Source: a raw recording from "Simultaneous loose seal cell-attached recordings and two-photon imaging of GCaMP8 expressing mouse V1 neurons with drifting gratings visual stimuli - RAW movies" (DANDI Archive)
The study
The authors tested jGCaMP8 calcium sensors in layer 2/3 pyramidal neurons of mouse primary visual cortex. Sensors were delivered by AAV (synapsin promoter). In lightly anaesthetized mice, imaging was combined with a loose-seal, cell-attached pipette recording action potentials from one neuron in the field.

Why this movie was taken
It is one of many recordings collected to relate fluorescence to action potentials; it was not chosen for what it shows. Cell bodies and neuropil express jGCaMP8f (brighter when calcium rises), about 100 µm deep. Top panel: fluorescence. Bottom panel: dF/F against each pixel's 25th percentile in the clip, black -16.4% to white +113.8%. The recorded putative pyramidal neuron is about 62% from the left and 34% from the top of each panel; its electrical trace is not shown. Pixels 0.39 µm. Clip 0-32.79 s, 201 frames, each averaging 20 raw frames (122 Hz; about 0.16 s per frame), so faster changes are blurred. Smoothed; no motion or bleaching correction. Full-field drifting gratings to the opposite eye (1 Hz, 0.05 cycles/degree): 315° 1.8-3.8 s, 360° 5.8-7.8, 225° 9.8-11.8, 180° 13.8-15.8, 360° 17.8-19.8, 45° 21.8-23.8, 225° 25.8-27.8, 90° 29.8-31.8.

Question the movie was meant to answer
Does fluorescence change in the recorded neuron or elsewhere in the field, when, and is any change related to the gratings or to the neuron's firing?

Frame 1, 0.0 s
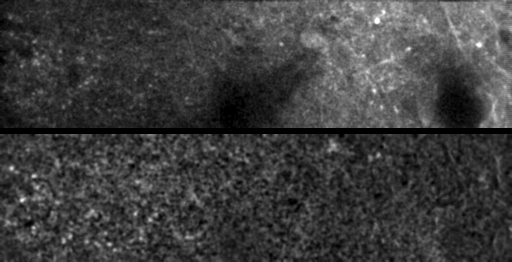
This is layer 2/3 of the mouse visual cortex, where pyramidal neurons combine input relayed from the eye with input from neighbouring cortical cells, and many fire preferentially to edges of a particular orientation or direction. An action potential opens voltage-gated calcium channels; calcium binds jGCaMP8f, which brightens, then dims as calcium is pumped out and buffered. Neuropil (dendrites, axons and boutons) carries the sensor too, so it can report synaptic and backpropagating activity from many cells. The gratings will test whether these cells respond and to which direction, while the pipette counts the recorded cell's spikes.

No grating has been shown yet. The recorded neuron's soma stands out modestly from the neuropil by its resting fluorescence but not in dF/F, and the pipette registers no spike. The neuropil is already active: on the dim side it sits about 18% above its quiet level, and one punctum, probably a bouton, is much brighter than that, so the specks are partly real calcium on top of photon noise. Thin dendrites and bright puncta mark the better-labelled side. The tapered dark shadow that narrows to the soma is very probably the recording pipette; the rounder dark areas are probably vessels or their shadows.

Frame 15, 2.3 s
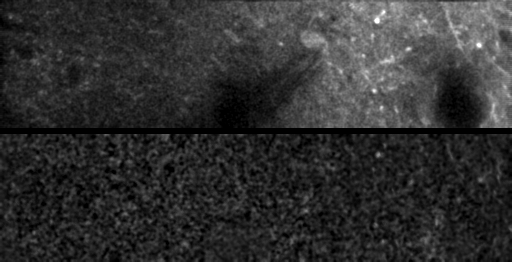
The recorded neuron fired spontaneously, about a second before the first grating. The pipette caught seven spikes between 0.7 and 1.1 s, and the soma brightens with them, by about 54% at 0.8 s, holds near 23% until 1.15 s and is near baseline by 1.5 s, as expected when calcium enters during a short burst and is then cleared. The dF/F forms a ring because the sensor reports mainly from the cytoplasm around a dimmer nucleus, the usual pattern for GCaMP that is largely kept out of the nucleus.

The neuropil rises with the cell. Its initial activity fades by 0.5 s, returns to about 22% at 0.8 s on the dim side, with a weaker rise on the well-labelled side, and ends by 1.5 s. Low photon counts or steady bleaching would not rise and fall this way, so many axons and dendrites were active together. The overlap with the somatic transient hints at shared network drive, common under light anaesthesia.

A short row of dim-side puncta, probably boutons along one axon, flickers at 1.6 s over quiet neuropil. Half a second into the 315° grating, neither soma nor neuropil shows a clear response.

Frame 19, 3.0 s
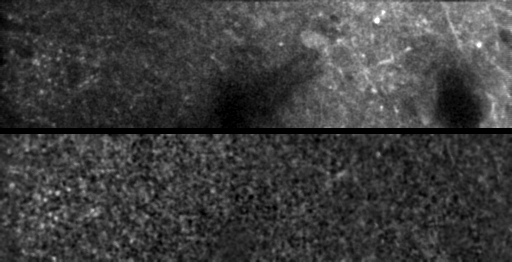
Neuropil becomes active about a second into the 315° grating. It stays quiet through 2.6 s. At 2.8 s a short row of dim-side puncta lights up over a diffuse rise, and by 3.0 s more puncta have joined while the row is less sharp. The row occupies the place that flickered at 1.6 s, so it is probably the same set of boutons along one axon, with calcium entering during spikes. The diffuse rise reaches about 19% on the dim side and is present, more weakly, across the rest of the field, which suggests many axons and dendrites joining a network event.

The recorded neuron is starting to fire: the pipette logs the first of five spikes at about 2.7 s, but its soma is only about 7% up at 3.0 s, no more than the surrounding neuropil, so fluorescence alone would not reveal these first spikes.

Cortical responses to grating onset usually begin within about 0.1 s, so this is late for an onset response. It could follow a later phase of the 1 Hz drift or be spontaneous network activity. Stable structures keep their positions and sharpness, so tissue movement does not explain it.

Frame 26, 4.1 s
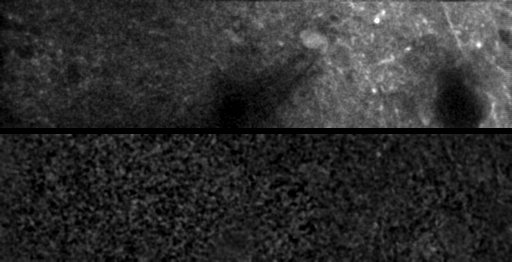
The recorded neuron fires late in the 315° grating. The pipette counts five spikes between 2.7 and 3.2 s; the soma climbs to about 23%, seen as a weak ring at 3.3 s, and is near baseline by 3.6 s. The rise is less than half that at 0.8 s although the spike number is similar, because these spikes are spread over half a second and jGCaMP8f calcium signals decay between them. A single further spike at 3.7 s coincides with a faint somatic rise of about 13% at 3.8 s.

Neuropil spreads from separate puncta to a broad rise at 3.1 s, as if many axons and dendrites were active together, then fades by 3.6 s, with a smaller rise at 3.8 s beside the single spike. The soma therefore joined neuropil activity that began with or just after its first spike. This second overlap strengthens the idea of shared network drive. A later drift cycle could have triggered it, but a similar event preceded any grating, so one trial cannot decide.

The last spike precedes grating offset, and the field is quiet by 4.1 s, so there is no offset response.

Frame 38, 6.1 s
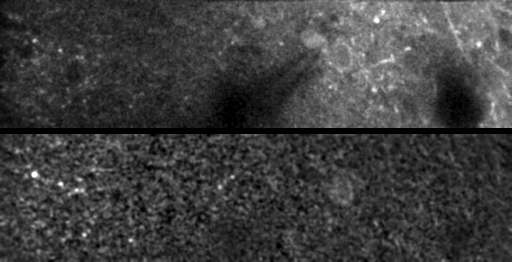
One dim-side punctum, probably a bouton or spine, becomes strongly active between 5.1 and 5.4 s, before the 360° grating starts at 5.8 s, so the grating did not start it. It more than doubles in one or two frames and is still nearly three times its quiet level at 5.9-6.1 s, with a string of neighbours that may lie on the same axon. jGCaMP8f dims within a few hundred milliseconds after brief firing, so this needs repeated spikes or synaptic input. No comparable jump occurs in stable structures elsewhere, so a focus shift is unlikely. The row seen at 2.8 s flickers again at 4.4 s and is gone by 4.6 s, a brief calcium transient.

The neuropil as a whole rises by about 10-16% from 5.2 s, also before the grating. A second neuron, beside the recorded one, brightens diffusely at 5.6 s and forms a clearer ring at 6.1 s, about 25%, some 0.3 s after grating onset. It probably fires a little, either as part of this ongoing activity or helped by the grating.

The recorded soma shows no matching rise yet; the pipette's first spike comes only at about 6.1 s.

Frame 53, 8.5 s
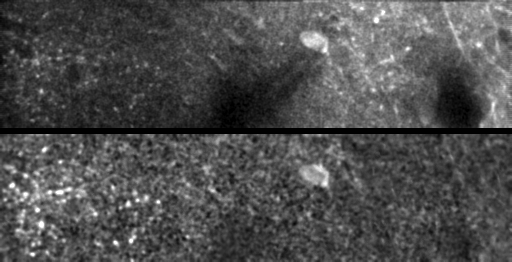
The recorded neuron fires twice in this stretch, once during the 360° grating and once after it. The pipette counts six spikes between 6.1 and 6.7 s, and the soma rises to about 26% at 6.2 s, with a visible ring, and again to 24% at 6.6 s. This starts about 0.3 s after grating onset, so it could be visual, although neuropil was already active. The cell is quiet from 7.1 to 7.9 s, the last part of the grating.

It then fires eleven spikes between 8.0 and 8.6 s. The soma jumps to about 36% at 8.0 s, 0.2 s after grating offset, sags to 20%, then climbs to 67% at 8.5 s, when the bright corner, probably the base of a dendrite, shares the calcium rise. An offset response could have begun this, but its second and larger part came later, with the screen blank.

Neuropil follows the same course across the field: about 34% at 6.7 s, sharply down by 7.05 s, at baseline at 7.9 s, then up to 39% at 8.5 s. The row of boutons lights up alone at 7.4-7.5 s. Stable structures do not shift, so these are calcium events. Shared drive therefore fits well. The second neuron's weak ring fades into the neuropil by about 6.4 s.

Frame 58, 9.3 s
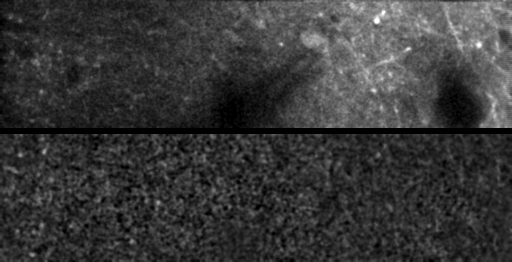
The recorded neuron stops firing and clears its calcium over about 0.7 s. Its last spike comes at about 8.6 s; the soma falls from 67% to 41% at 8.7 s, 23% at 8.9 s and 7% at 9.3 s, with no sign of further firing. Part of the slower tail is light from the active neuropil around it.

The network outlasts the cell. Neuropil on the dim side stays between 32 and 42% and peaks at 9.0 s, some 0.4 s after the recorded neuron's last spike, with the same rows of puncta lit and a parallel, smaller rise on the well-labelled side. It then drops to about 8% by 9.3 s. So many axons, boutons and dendrites kept firing or receiving input after this one neuron fell silent, and the fast collapse fits a network active state switching off. Stable structures hold their position and sharpness throughout, so the lit rows are probably not boutons merely moved into focus.

The screen is blank, so this is not a response to a grating that is showing; it is most likely spontaneous, though activity set off around the previous offset could have carried on.

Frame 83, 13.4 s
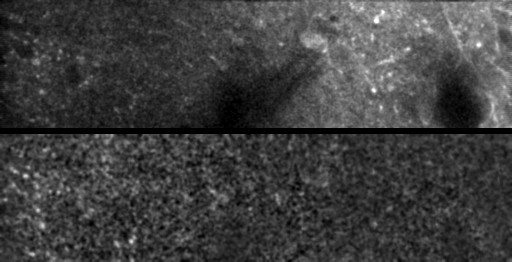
The recorded neuron is nearly silent through the 225° grating and fires weakly afterwards. The pipette logs one spike at 9.9 s, about 0.1 s after onset, but the soma rises no more than the surrounding neuropil, so the image cannot resolve it. There is no further spike until two at 13.4 s, 1.6 s after offset, when the soma shows a faint ring of about 14%.

Neuropil rises briefly to about 17% at 9.8 s. The bouton row peaks then and the strong punctum lights up with it, but the row was already brightening at 9.7 s, before the grating, so an onset response is doubtful. From 10.2 to 12.5 s the whole field is quiet, the longest pause so far, and most of it falls within the grating; this direction clearly does not hold the network active.

The same punctum, probably one bouton, brightens again at 12.6-13.1 s with the screen blank, so its activity does not require a grating. Neuropil then builds to about 25% at 13.3 s, just ahead of the two spikes, again overlapping the somatic signal. Stable structures do not change, so shared spontaneous drive fits better than a focus shift.

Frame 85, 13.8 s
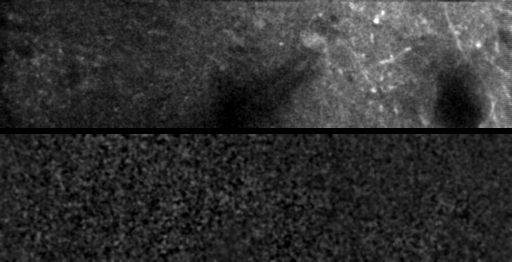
The event at 13.4 s ends abruptly, and the network falls quiet just as the 180° grating is due to begin. By 13.6 s the recorded neuron's faint ring is gone, with no further rise at 13.8 s. The pipette counted two spikes at 13.4 s, so this is what a pair of spikes looks like here: a rise of about 14% that is buffered and pumped away within one or two averaged frames.

The neuropil loses its puncta and its diffuse rise in the same step, falling from about 19% to 4% and then to baseline by 13.8 s. So fast a fall suits jGCaMP8f after brief shared activity in many axons and dendrites, and it happens across the field while stable structures stay where they were.

This activity ended before the grating, which supports a spontaneous origin. The 13.8 s frame is too close to onset to show a visual response, but gives a quiet baseline for judging one.

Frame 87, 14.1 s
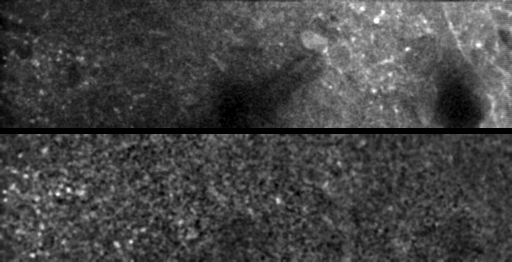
Neuropil lights up about 0.3 s into the 180° grating, after staying near baseline through 13.9 s. At 14.1 s many puncta, including a short cluster in a row, stand out over a diffuse rise of about 24% on the dim side, with a weaker rise across the well-labelled side. This is early enough to be a visual response: boutons, spines or dendrites could be taking up calcium as the grating drives their cells. One trial cannot show this, since similar events occurred with the screen blank.

The structures that do not carry activity keep their position and pattern in this step, so most of these puncta probably brightened with calcium rather than moved into focus.

The recorded neuron joins at the same moment: the pipette logs the first of four spikes at about 14.1 s. Its soma is about 14% brighter but forms no clear ring yet, with a small bright spot near the presumed dendrite base. The second neuron beside it is up by about 18%, more than the nearby neuropil, so it may be firing too.

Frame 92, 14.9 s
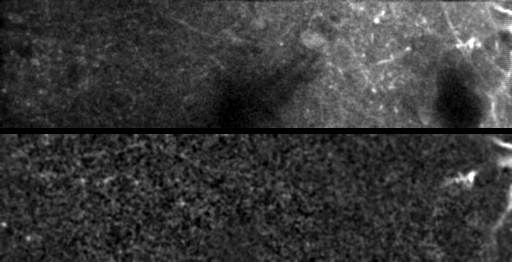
One cell on the well-labelled side, beyond the recorded neuron, probably takes up a large amount of calcium about a second into the 180° grating. At 14.8 s a branched process next to the dark vessel and thick processes at the field's edge light up in the same frame, by 30-40%, and all are brighter still at 14.9 s. Their common onset suggests dendrites of one neuron with its soma outside the plane, filled by a spike burst or a dendritic calcium or plateau potential, which can flood whole branches with calcium (PMC4166350). A glial process at the vessel that happens to carry the sensor cannot be excluded. Most reference structures away from these branches hold steady, so movement does not explain it. A drift phase of the grating might have triggered it, but so might spontaneous activity.

Before this, the recorded neuron's four spikes at 14.1-14.3 s carry its soma to about 25% at 14.3 s, fading by 14.6 s. The second neuron brightens diffusely to about 30% at 14.4 s, well above the neighbouring neuropil, and neuropil peaks at 14.3 s and fades by 14.9 s. Both cells and the network therefore became active 0.3-0.6 s after onset, a possible brief visual response.

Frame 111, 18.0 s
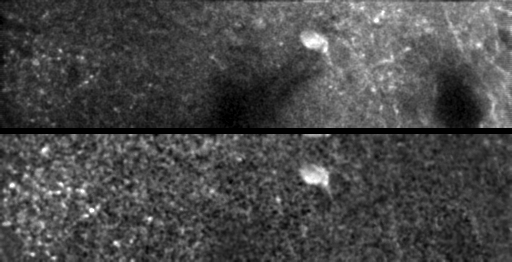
The recorded neuron fires its strongest burst so far, ten spikes between 17.7 and 18.0 s. Its soma is at baseline at 17.5 s, 64% up at 17.9 s and 84% up at 18.0 s, and the signal runs from the dendrite base into a thin process, as expected if spikes backpropagate and open calcium channels there. The first spikes come about 0.1 s before the second 360° grating starts at 17.8 s, so the grating did not trigger the burst. The bright sliver at the field's edge in line with the soma is its scan flyback image, not a second active cell. Neuropil rises with it to about 33%, consistent with shared drive.

The cell also fires four spikes at 16.0 s, 0.2 s after the 180° grating ends; its soma rises by 32%, with a ring, and neuropil rises by 19%. This could be an offset response or another spontaneous event.

The branched process and the edge processes peak together at 15.3 s, about 65% up. The branch is dark by 15.9 s, while the edge processes fade more slowly, until about 17 s. Calcium entry lasting about half a second or more, longer than a single spike needs, best explains this.

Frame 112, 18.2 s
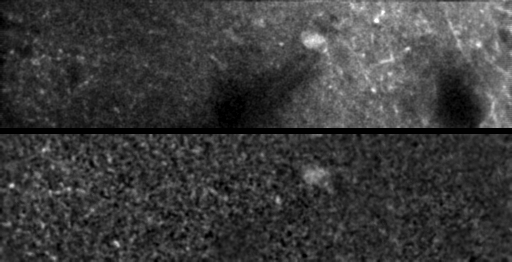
The recorded neuron ends its burst and is already clearing calcium, although the 360° grating is still on. The pipette's last spike is at about 18.0 s, and within one averaged frame the soma's rise halves, from about 84% to 42%, while the thin process at its base almost disappears. So fast a fall fits jGCaMP8f releasing calcium as the cell pumps and buffers it, with no further firing. Thin processes have more membrane for their volume and so tend to clear calcium faster, which may explain the process fading so completely. The sliver in line with the soma dims too, supporting its reading as a flyback image.

The neuropil quietens in the same step: on the dim side its rise drops from about 33% to 13%, while one row and a few separate puncta persist weakly. This fits the end of shared activity, with no sign of a tissue shift.

The burst began just before the grating and stopped within about 0.2 s of its onset, so it was most probably spontaneous, and sustained firing to this direction looks unlikely so far.

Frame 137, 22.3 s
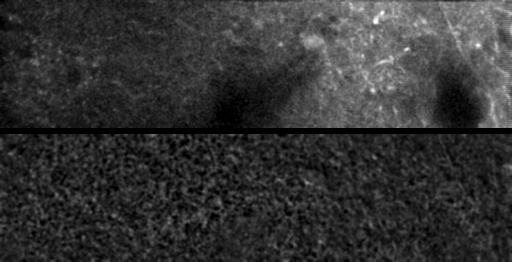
The recorded neuron does not keep firing to the 360° grating, but it bursts again as that grating ends. Its soma falls to about 5% by 18.9 s and stays quiet until 19.7 s. At 19.8 s, at offset, the pipette counts six spikes and the soma jumps by 53%, with a clear ring, then clears by 20.5-20.8 s. An offset response is possible; so is another spontaneous event. Two spikes at 21.2 s, with the screen blank, and two at 21.9 s, about 0.1 s after the 45° grating starts, each give a rise of about 20%.

Neuropil rises with each of these events, to about 20% from 19.8 to 20.5 s, 18% at 21.5 s and 11% at 22.0 s, and the bouton row lights up at 21.3-21.5 s. Shared drive again fits.

The strong dim-side punctum, probably a bouton or spine, is lit from 19.2 s to 21.0 s, across grating offset, and is mostly dim by 21.2 s. That outlasts a single jGCaMP8f transient, so it needs repeated spikes or input; stable structures do not move meanwhile.

Half a second into the 45° grating the field is quiet. At 22.3 s the tissue begins a small sideways shift, which draws the thin dF/F line along the long dendrite.

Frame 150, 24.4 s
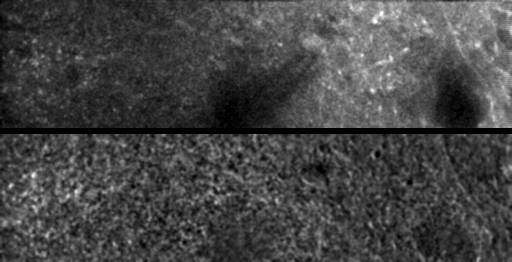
Fine axons and dendrites become active together just after the 45° grating ends, without a visible response in the recorded cell. Neuropil rises weakly to about 11% at 23.3 s, is at baseline by 23.6-23.8 s, jumps to 18% at 23.9 s, dips at 24.3 s and rises to 24% at 24.4 s, when several puncta, probably boutons or spines, stand out. Calcium entering many processes at once would give this diffuse rise. Its start within about 0.2 s of the end of the grating allows an offset response, but similar events arose at other times with the screen blank, so spontaneous network activity remains a good explanation.

The pipette logs a single spike at 23.3 s, during the weak rise, and none in the stronger one. The soma stays within about 4% of baseline, so a lone spike is lost here. Its dF/F shows a dark upper edge and a thin bright lower edge, and the long dendrite keeps its bright line, which fits a sideways tissue shift of roughly 0.4 µm. The shift is in place from 22.6 s, through the quiet 23.8 s frame, so it does not explain the neuropil rise.

After its two early spikes, the cell gave no sustained response to the 45° grating.

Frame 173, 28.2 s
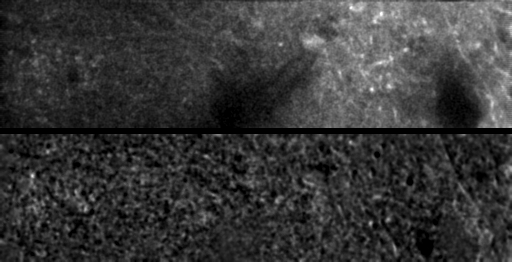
The recorded neuron fires strongly during the second 225° grating. The pipette counts ten spikes between 26.1 and 27.2 s and five more at 27.7-27.9 s. The soma rises by 35% at 26.6 s and 49% at 26.7 s, falls, rises again to 28% at 27.2 s and to 34% at 27.9 s, and is near baseline by 28.2 s. The first spikes follow onset by 0.3 s, so the grating may have contributed, but the first 225° trial gave one spike, so tuning to this direction is unsupported.

The network was already active. Neuropil on both sides of the field climbs abruptly at 24.4-24.6 s and stays up for about two seconds, 28-39% on the dim side, the longest active period in the movie so far, before dropping at 26.9 s. The strong punctum stays about three times its quiet level for most of this, and the bouton row peaks at 25.7-25.9 s. For its first 1.5 s the recorded cell fires only once, at 24.8 s, so network activity does not always recruit it. Two briefer neuropil rises, at 27.2 and 27.9 s, accompany its later spikes.

The tissue drifts slowly out of its first plane, and shifts again from 28.0 s, but these changes do not match the sharp start and end of the neuropil activity. The last spikes straddle grating offset and began before it.

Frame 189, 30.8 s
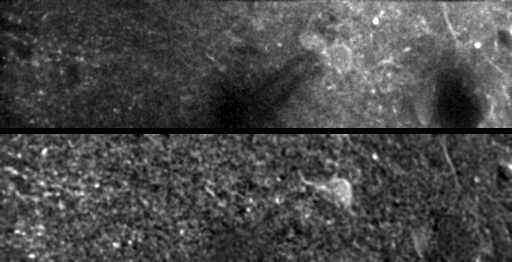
A second neuron, directly beside the recorded one, fires about 1 s into the 90° grating. By 30.8 s its cytoplasm forms a bright ring, about 62% up from a quiet state at 30.5 s, and the dF/F signal continues into a thin process, probably its dendrite, passing along the edge of the recorded soma. The rim on the recorded soma itself was already there after the tissue shift. Axons and dendrites across the field rise with it, by about 30% on the dim side, with several rows of puncta, suggesting shared drive.

The tissue refocused before the grating: between 29.2 and 29.5 s the long dendrite is truncated and new puncta and a pale area beside the vessel appear. These stay put through 30.8 s, while the neuron and neuropil are still quiet at 30.5 s, so calcium best explains the rise. The timing suits a later drift phase rather than onset, but spontaneous activity remains possible.

The recorded neuron takes part only slightly: the pipette logs one spike at 30.6 s, and its soma rises no more than the neuropil around it. Neighbouring cells can thus join the same event very unequally. Earlier, the bouton row flickers at 28.7 s with the screen blank.

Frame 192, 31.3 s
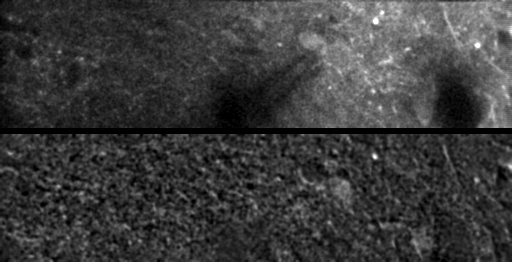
The second neuron passes its peak but stays active while the 90° grating is still on. Its rise halves in one averaged frame, from about 62% to 31% at 31.0 s, and the bright part of the adjoining process fades with it. The pale area beside the vessel stays put, so the tissue had not moved back; this strengthens the reading of the rise as calcium. The signal then holds at 31-34% through 31.3 s. After the recorded cell's bursts jGCaMP8f kept falling over this time, so this plateau more likely means further spikes in the second neuron than lingering calcium alone.

Neuropil on the dim side also halves in the first step, to about 17%, lingers at 31.2 s and is down to about 8% by 31.3 s, so the shared event ends in stages. One punctum, probably a bouton or spine, is bright at 31.2 s and dim by 31.3 s, suggesting local firing or input.

The pipette logs no spike here, and the recorded soma forms no ring, so the two neighbours are clearly not locked together. The second neuron's activity, if visual, rests on one trial, which cannot establish tuning.

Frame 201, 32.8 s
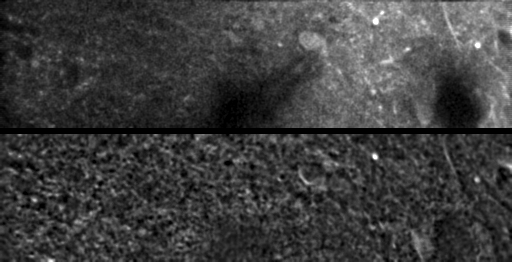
Many fine axons and dendrites become active together as the 90° grating ends. Neuropil is near baseline at 31.5 s, rises from 31.6 s to about 19% at 31.8-32.0 s and fades by 32.1 s. The bouton row lights up at 31.6-31.8 s. The pale area beside the vessel stays put, favouring calcium over movement. The rise begins before offset, so it is not an offset response. With the event at 30.8 s and a weaker one, about 11%, at 32.8 s, activity recurs about every second here. That resembles the 1 Hz drift, but the last rise comes with the screen blank and the intervals between earlier events were irregular, so a slow network rhythm, common under anaesthesia, is the simpler reading.

The second neuron is not yet silent: it sits at about 17% at 31.5 s, climbs again with the neuropil to 28% at 32.0 s and is down to about 9% by 32.5 s, which suggests a few more spikes.

The pipette logs one spike at 32.7 s; the recorded soma rises by about 11%, no more than the neuropil, so it cannot be told from background. Its one-sided bright rim comes mainly from displacement. Overall, its bursts show no consistent link to the gratings.

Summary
Layer 2/3 pyramidal neurons combine visual and local cortical input. Their action potentials open calcium channels, and jGCaMP8f brightens until the calcium is buffered and pumped out. The recorded neuron fired in short, irregular groups throughout, 80 spikes in all. Groups of four or more gave clear somatic rises of about 23-84%: at 0.8, 3.3, 6.2-6.6, 8.0-8.5, 14.3, 16.1, 18.0, 19.8, 26.7 and 27.9 s. Pairs gave about 14-24%, and single spikes were mostly lost in the neuropil signal. The largest rises included the presumed dendrite base. Somatic signal usually halved within one or two averaged frames after a burst.

Axons, dendrites and boutons were active in recurring events across the whole field, largest in dF/F on the dim side, and the recorded cell fired mainly within them. Some events ran on without it (9.0 s, and most of 24.6-26.0 s). A neighbouring neuron fired at 30.8 s, when the recorded cell gave one spike, and more weakly near 6.1 and 14.4 s. A branched process beside a vessel was active for about a second around 15.3 s. Tissue movement matters only from 22.3 s, with steps near 28.1 and 29.3 s; it does not explain the earlier activity.

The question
Largely answered for firing, not for vision. Fluorescence in the recorded soma follows its spikes closely: larger spike groups gave larger rises, and no rise above about 12% came without spikes. It also changes in a neighbour, a branched process and the neuropil. No consistent link to the gratings appears. About half the spikes fell during gratings, which filled about half the clip. The 0.8 s burst preceded any grating and the 18.0 s burst began about 0.1 s before onset. Repeats disagreed: six spikes early in the first 360° grating, but in the second only the burst that had already begun; one spike in the first 225° grating, but more than ten in the second. Bursts began within about 0.2 s after three offsets (8.0, 16.0, 19.8 s) but not after 11.8, 23.8 or 31.8 s, and such alignment could arise by chance. Activity 0.3 s into the 360° (6.1 s), 180° (14.1 s) and second 225° (26.1 s) gratings could be visual, but there are too few trials to tell.

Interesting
1. The recorded cell's spikes fell inside field-wide neuropil events: dim-side neuropil averaged about 20% above its quiet level in frames with spikes and 7% in the others. This looks like alternating active and silent network states, as known in anaesthetized visual cortex (PMC7900541, rats). High confidence in the coupling, moderate in the interpretation. Test: record a local field potential and compare awake mice.

2. A branched process beside the vessel and thick processes at the field's edge lit up together at 14.8 s, peaked near 65% at 15.3 s and faded over 0.5 to 1.5 s, slower than the recorded soma. They could be dendrites of one neuron with sustained spikes or a plateau potential; a glial process is less likely under this promoter. Moderate confidence that it is calcium, low on the cause. Test: image the whole cell in several planes with a structural marker.

3. One dim-side punctum, probably a bouton or spine, switched on abruptly and stayed bright for one to two seconds at 5.2-6.9, 19.2-21.0 and 24.6-26.7 s, sometimes before the neuropil rose. This suggests repeated spikes or local input. Moderate confidence, since it recurred without matching movement. Test: add a calcium-insensitive marker and image faster.

